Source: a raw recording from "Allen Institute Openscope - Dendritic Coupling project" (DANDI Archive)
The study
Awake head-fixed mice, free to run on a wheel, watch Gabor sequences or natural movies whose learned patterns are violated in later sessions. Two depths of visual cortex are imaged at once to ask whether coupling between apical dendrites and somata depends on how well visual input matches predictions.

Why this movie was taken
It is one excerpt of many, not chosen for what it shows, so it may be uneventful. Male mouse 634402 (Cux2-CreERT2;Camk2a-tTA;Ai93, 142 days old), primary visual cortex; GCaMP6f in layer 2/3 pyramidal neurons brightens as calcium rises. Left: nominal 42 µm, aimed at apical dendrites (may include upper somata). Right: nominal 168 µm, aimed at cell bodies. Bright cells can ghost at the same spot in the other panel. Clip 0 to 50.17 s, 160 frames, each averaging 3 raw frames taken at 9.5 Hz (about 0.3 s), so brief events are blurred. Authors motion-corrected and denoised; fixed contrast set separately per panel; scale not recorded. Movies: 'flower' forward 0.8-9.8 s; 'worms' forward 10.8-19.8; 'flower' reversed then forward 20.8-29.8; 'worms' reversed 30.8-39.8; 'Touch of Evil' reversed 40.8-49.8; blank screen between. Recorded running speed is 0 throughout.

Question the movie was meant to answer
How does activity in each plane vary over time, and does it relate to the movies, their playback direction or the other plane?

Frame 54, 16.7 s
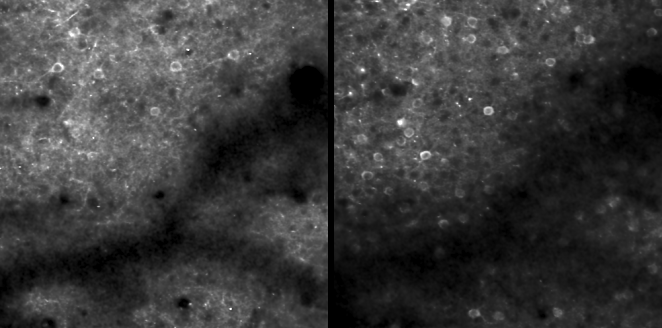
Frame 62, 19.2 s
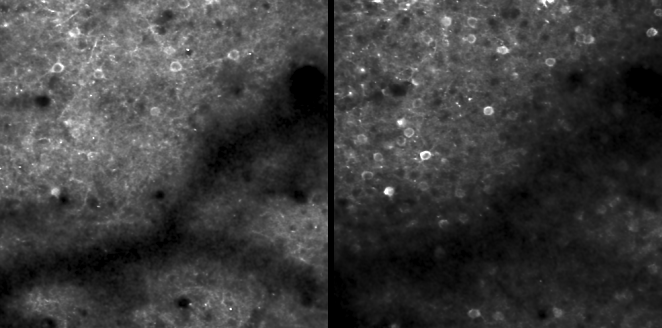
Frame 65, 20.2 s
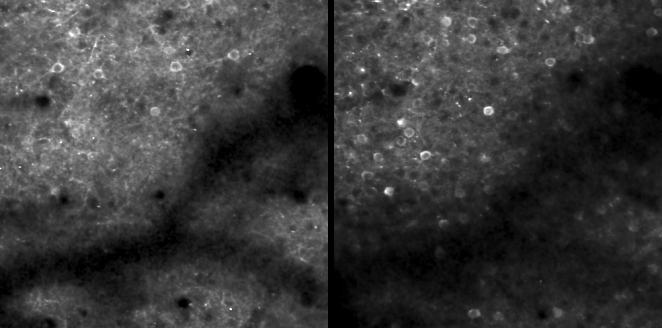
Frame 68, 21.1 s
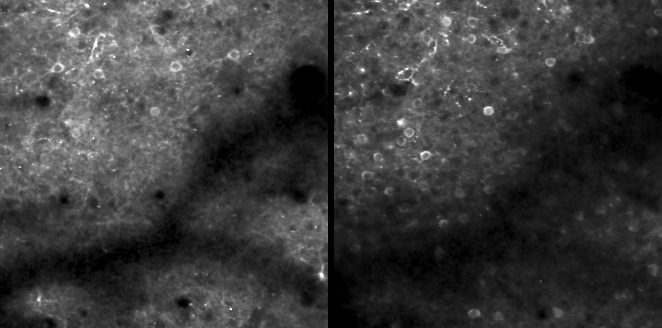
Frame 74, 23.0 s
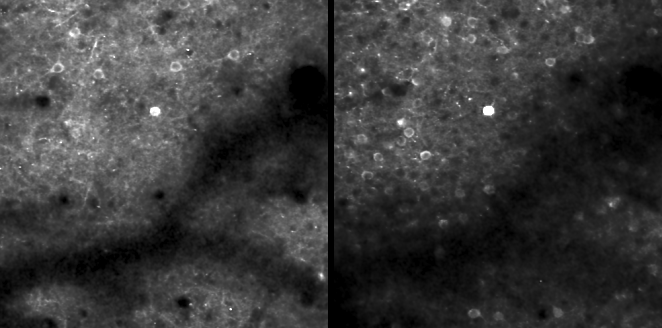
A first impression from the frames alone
The arbor's brief flash sits on a dim, arbor-wide calcium elevation lasting about 6 s. Seen: the close-ups already show the loop, the line running up from it and dots along the far-side strip faintly lit at 18.6, 19.2, 19.9 and 20.2 s, before the flash at 21.1-21.5 s. The same outline stays faintly visible at 22.7, 23.0 and 24.3 s. I cannot make it out from 0 to 16.7 s, and it has mostly gone by 25.6 s. Notes 9 and 10 describe only a fast event triggered around reversed 'flower' onset. Inference: the arbor was already recruited late in 'worms' and through the blank, so movie onset did not start the process. A slow elevation with a sub-second all-branch peak could be low-rate firing that ends in a dense burst, a dendritic plateau, slow store release that then triggers spikes, or a non-pyramidal or glial cell. The slow part weakens the argument from speed alone that this is ordinary back-propagation.

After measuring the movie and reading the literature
The slow glow is probably a denoising echo
A faint glow about three seconds before and after a dendrite's brief flash is probably not real calcium: 249 of 289 other brief flashes in six recordings have a similar faint glow on both sides, usually with edges at the same frame count, as expected if denoising software borrows signal from past and future frames.

The deciding test, the same trace in raw undenoised frames, could not be run: only denoised movies were available. What follows rests on a signature.

A dendritic arbor in the deep plane flashes for under a second at 21.1-21.5 s. The first reader saw it glow faintly for about 3 s before and after, and proposed that it was already active before the reversed movie began.

The glow is in the file. With local background removed, the branches are flat to frame 57, step up at 58-60, hold at about 5% of the flash, and step down at 79-81. Five of six scored fragments show it; the sixth does not, and an unscored upper-edge fragment ramps. Nothing moved by more than 0.05 px.

The shape is unlike calcium: a box about ten movie frames either side of the flash, ending abruptly. Ten movie frames are 30 raw frames. The authors denoised these movies, and common denoisers predict each frame from past and future frames. A simulated flash leaked over 30 raw frames each way fills frames 58-79, while our own 3-frame averaging adds nothing before the flash.

If so, unrelated flashes should carry the box. Of 289 others in six movies from three mice, 267 are raised before, 263 after and 249 on both sides. The step at the predicted edge is upward in 260 of 289, against 163 of 289 for a control step just earlier. Many masks share an event, so the independent number is smaller. Eleven of 12 panels show the edge in their median. A soma here that flashed two frames earlier has its box two to three frames earlier.

Frame rate separates software from cells. In the shallow panel of the 11.2 Hz movie the edge is at -10.35 frames (-10.71 to -10.04), where a process fixed in seconds would put it near -12. This is one panel. The deep panel of that movie goes against a uniform artefact: its pedestal is only 1.8%, with 22 of 33 masks raised before and no clear edge. I do not know why.

The observation is confirmed; its interpretation is not supported. The branches' pedestal is no larger than that of ordinary events, so it is not evidence that the arbor was recruited late in 'worms', nor against back-propagation. The flash itself stands. The denoiser's identity and window are inferred; I could not open the DeepInterpolation paper.

The nearest paper opened, PMC12552699, warns that wide temporal windows make restored signals depend on the future. What is added is the measured echo in these six clips. In them, weak signals within about 30 raw frames of a bright event should not be read as precursors or after-activity without raw data.

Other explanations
1. Real slow calcium elevation (low-rate firing, plateau or store release), about 5%. For: most branches show it, it follows the flash's outline, and top4 ramps upward before the flash. Against: box shape, abrupt end at frame 80, and a similar box around unrelated events in 11 of 12 panels. Test needed: raw undenoised trace; not available.
2. z-shift or motion, <1%. Against: shifts <=0.05 px, little change in other structures. A pure focus change was tested only through those structures.
3. GCaMP6f decay: contributes to frames 71-76 but cannot explain the pre-flash half or the drop at 79-81.
4. Neighbouring soma or neuropil in the mask, <1% for the branches after ring subtraction.
5. Our preparation of the movie (3-frame averaging, shrinking, contrast, excerpting): averaging a synthetic flash gives exactly 0 in frames 58-67. Shrinking and fixed contrast do not mix time. The excerpt is continuous, with no duplicated frames. These cannot make it; the authors' upstream denoising can.
6. Glia or non-pyramidal cell: not tested; the slow phase no longer supports it.

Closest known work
Nearest opened: PMC12552699 (FAST; passages). Same: says denoisers with wide temporal inputs cause a 'phantasm of temporal causality, wherein signal restoration highly depends on future signals'. Differs: a general warning about very fast imaging; no pedestal of fixed frame width in the passages read.
PMC10555843 (SUPPORT; passages). Same: says DeepInterpolation and DeepCAD-RT predict a frame from past and future frames and are biased when dynamics are fast for the frame rate. Differs: voltage imaging; its 30+30 frames describe SUPPORT's own U-Net.
PMC11519979 (DeepVID v2; passages). Same: many input frames over-smooth traces. Differs: voltage imaging.
PMC10766531 (SRDTrans; passages). Same: DeepInterpolation loses high frequencies and is inaccurate at low rates or for fast activity. Differs: no pre-event pedestal in the passages read.
PMC8833814 (DeepInterpolation): could not be opened; the Allen 30+30 window is from memory.
Left as new: only the measured size and width of the echo in these six clips, a technical note and not biology.

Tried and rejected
First whole mask: contaminated by two somata; replaced by branch masks with ring subtraction.
Focus or drift: rejected. Averaging by 3: rejected by simulation.
Selection forcing the shape: the criterion caps signal beyond +/-4 frames at 30-40% of peak and has no edge at 10; loosening it and holding out the arbor flash kept the edges, and the control step at -15 to -12 is near zero.
Pooling the two panels of the 11.2 Hz movie hid that the deep one is weak; the frame-rate test is now limited to the shallow panel.
Small panels give loose edges: 264 shallow (n=5) -15.66 to -10.55; main deep (n=19) -11.95 to -10.03.
Searches for DeepInterpolation by name returned nothing useful.

